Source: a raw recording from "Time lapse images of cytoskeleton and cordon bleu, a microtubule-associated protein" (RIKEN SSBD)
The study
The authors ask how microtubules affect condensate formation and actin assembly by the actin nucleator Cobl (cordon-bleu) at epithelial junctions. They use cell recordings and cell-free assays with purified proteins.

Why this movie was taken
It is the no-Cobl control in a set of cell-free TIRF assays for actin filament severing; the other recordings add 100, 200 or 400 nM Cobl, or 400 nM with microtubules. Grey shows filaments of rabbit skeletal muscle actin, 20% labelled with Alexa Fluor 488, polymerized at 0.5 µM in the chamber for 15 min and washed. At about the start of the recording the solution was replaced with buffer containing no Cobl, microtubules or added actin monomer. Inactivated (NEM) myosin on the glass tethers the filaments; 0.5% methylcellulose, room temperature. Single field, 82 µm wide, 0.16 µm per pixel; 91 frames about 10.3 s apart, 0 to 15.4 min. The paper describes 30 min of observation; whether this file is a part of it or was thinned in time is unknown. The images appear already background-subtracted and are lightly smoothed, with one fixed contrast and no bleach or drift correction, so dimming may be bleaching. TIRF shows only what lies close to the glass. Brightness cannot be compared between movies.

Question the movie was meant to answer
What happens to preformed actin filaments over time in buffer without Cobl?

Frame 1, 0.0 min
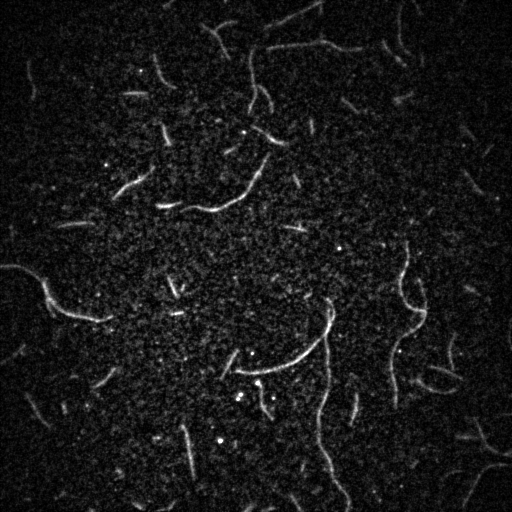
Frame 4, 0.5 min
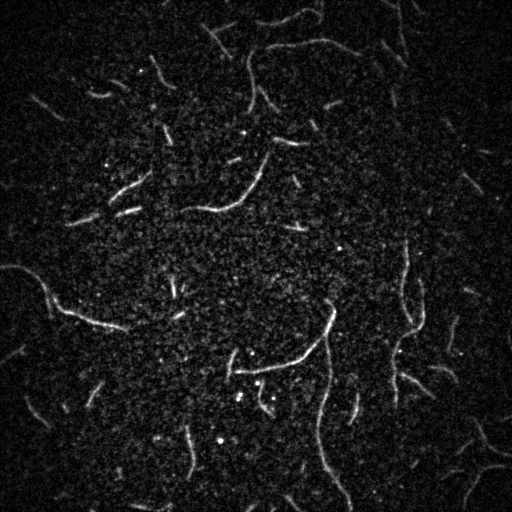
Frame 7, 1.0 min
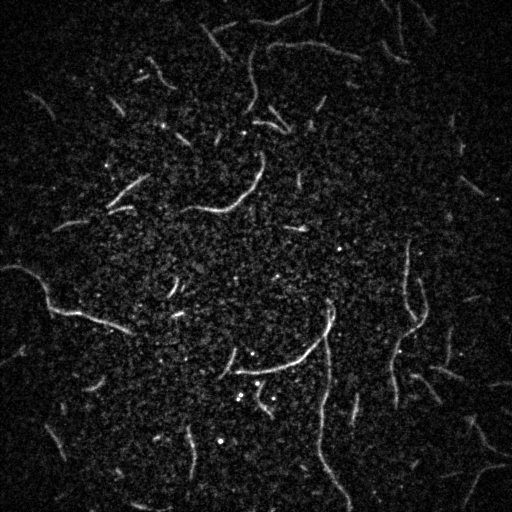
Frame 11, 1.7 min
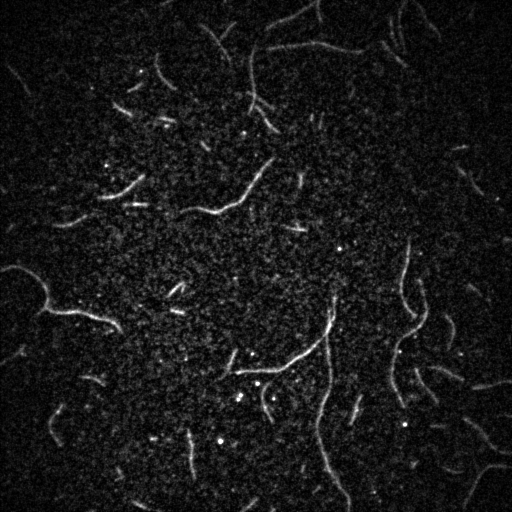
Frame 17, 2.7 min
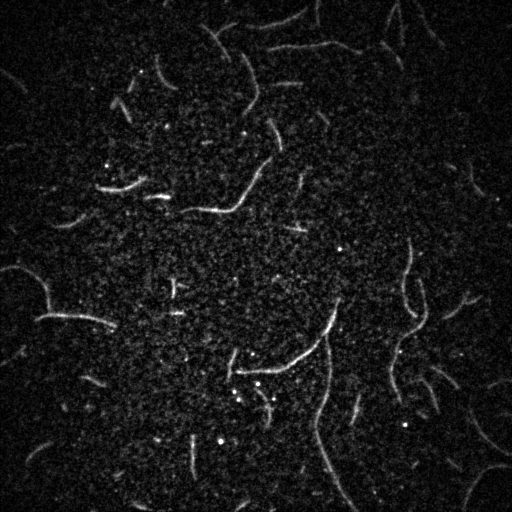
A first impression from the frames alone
Fast end loss starts late and at different times in different filaments. Seen: the lower-right filament keeps about 5.5 µm until about 4.6 min, shrinks at about 1 µm/min, and halts near 1.3 µm. The lower-left filament keeps close to 4 µm for minutes, then falls to about 2 µm between roughly 9 and 11.8 min. The central curve stays near 18 µm. Established: bare ADP barbed ends should shorten as soon as monomer is gone, and the reported oddity in other work is that shrinking filaments pause. Here stable filaments switch into shrinking, the opposite direction. Inference: an end block may be released at random (a trace capper, a myosin contact at the end, a photo-crosslinked subunit), or a hidden break may expose a fresh end. Shared buffer cannot explain the different onset times. Only two clear onsets were seen, so this may be chance.

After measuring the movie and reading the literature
Two resting actin filaments later begin to shrink
In a washed chamber without added protein, 2 of 23 tracked actin filaments changed little for about 4 and 9 minutes and then shortened from one end, while one other shortened fast from the start and then slowed and most hardly changed.

The cause of the late shrinkage is untested. The film has no polarity mark, no replicate without Cobl, and no change of tether density or light. What follows is a count and a reading of it.

The film shows preformed muscle actin after washing, with no Cobl and no monomer added. Bare ADP barbed ends should shorten at once. Of 23 filaments that could be followed, 2 waited and then shrank, 1 shrank at once and then slowed, and 14 changed by no more than 0.06 um/min.

The lower-right filament swings about one fixed end. Its free end recedes from about 4.1 min at 0.96 um/min to a stub of 1.3-2 um, with light lost in step. The waiting phase is not clean: length falls at 0.35 um/min over frames 8-25 while intensity is flat. The fall may also consist of two faster drops. The reported halt is at the resolution limit.

The lower-left filament began to shorten at about 8.6-9 min, at 0.65-0.69 um/min. This appears when frames 14-68 are fitted; on the full track, with early motion and a bad last link, a straight line did better. Its tip had been still to about a pixel and came loose at frames 51-54, about when loss began. Which came first is not resolved.

A third filament lost 0.98 um/min to frame 16 and then 0.19, before the first had started. One bath therefore held ends that were fast, slow and waiting, and shared monomer or ageing alone cannot set the timing.

The single-rate fits of two filaments agree with published ADP barbed-end loss, near 0.97 um/min. I infer that ends change between inactive and active states, at about even odds. A tip contact fits one filament of two; the other had a free tip. Breakage near the tip is the main rival.

The data are single-plane images without projection; light smoothing and background subtraction cannot move one end of a filament by micrometres, but tilt and blur of a swinging stub can shorten its apparent end value. The 10 s interval, or thinning of the file, could hide brief breaks.

The four Cobl films gave no clear case in 70 tracks, with one unresolved in 200 nM Cobl and a stricter duration filter. They are not replicates.

Inactive ends on tethered filaments are known (PMC4375888), as are pauses at scattered times (PMC3181223). What remains is the order, waiting before fast loss, in two filaments. The source paper could not be read.

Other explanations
1. Breakage near the tip, losing a piece or exposing a fresh end (about 25%). For: A's possible stepped fall; PMC4375888 shows a filament that fragments at 488 s and then depolymerizes from the new end. Against: no detached piece could be assigned to A or B, though small mobile fragments of unknown origin pass close to A at f23-35; that paper reports under 1 break per 200 filaments without filamin.
2. Residual monomer near the critical concentration, with local or slow changes (10%). For: 14 of 23 filaments hardly change. Against: the order of E, A and B.
3. Phosphate release as the delay (under 5%). Jégou's 0.0074/s is a half-time near 94 s, too short for B, and should be shared.
4. Tip leaving the TIRF layer, motion blur, bleaching (about 5%). Integrated intensity falls with length, but a tip tilting away would also lower it; what speaks against this is a lasting, one-ended loss. Late A (f45 on) is a faint swinging stub and is most exposed.
5. Fit selection (about 5%). B's window was post hoc and many tracks were screened; several early or crossing tracks gave false change points.

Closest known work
Nearest: PMC4375888 (Crevenna et al. 2015, opened). Same: TIRF, tethered single filaments including NEM-myosin; 40 of 40 swivelling pointed ends inactive at the start under depolymerizing conditions, 12 of 55 depolymerizing at medium to high tether density; barbed ends pause occasionally; one filament begins to depolymerize after a break. Differs: about 0.3 uM monomer, identified ends, slow pointed-end loss (0.4/s with NEM-myosin).
PMC3181223 (Jégou et al. 2011, opened). Same: ADP barbed-end loss rate; pauses starting at times that vary strongly between filaments over about 10 min. Differs: shrink first, then pause, as in E; seeds in flow without side tethers.
Niedermayer et al. 2012 and Kuhn & Pollard 2005: known only as cited in PMC4375888, not opened.
Left as new: at most the order (wait, then about 1 um/min) in 2 filaments of one film.

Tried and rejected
A mobile neighbour of A (f1-31) as in-field control: identity not secure. Left-hand filament x32 y281 (12.5 to 9.5 um, then steady): slides, and crosses another filament and the edge. Change points at first frames or crossings (x107 y93, x405 y318, x172 y286): tracking merges or uncertain identity. x46 y428 (-0.73, then -0.08 um/min): only 3 BIC units better than a line, not counted. B on its full track gave no change point. My first draft called the interpretation partly supported at 65%, and left out A's pre-onset slope, the steeper two-step rates and the unresolved 200 nM track; these are now included. The frame-by-frame check of the 200 nM track was not done because the call budget was spent. A check gave no output and was repeated.

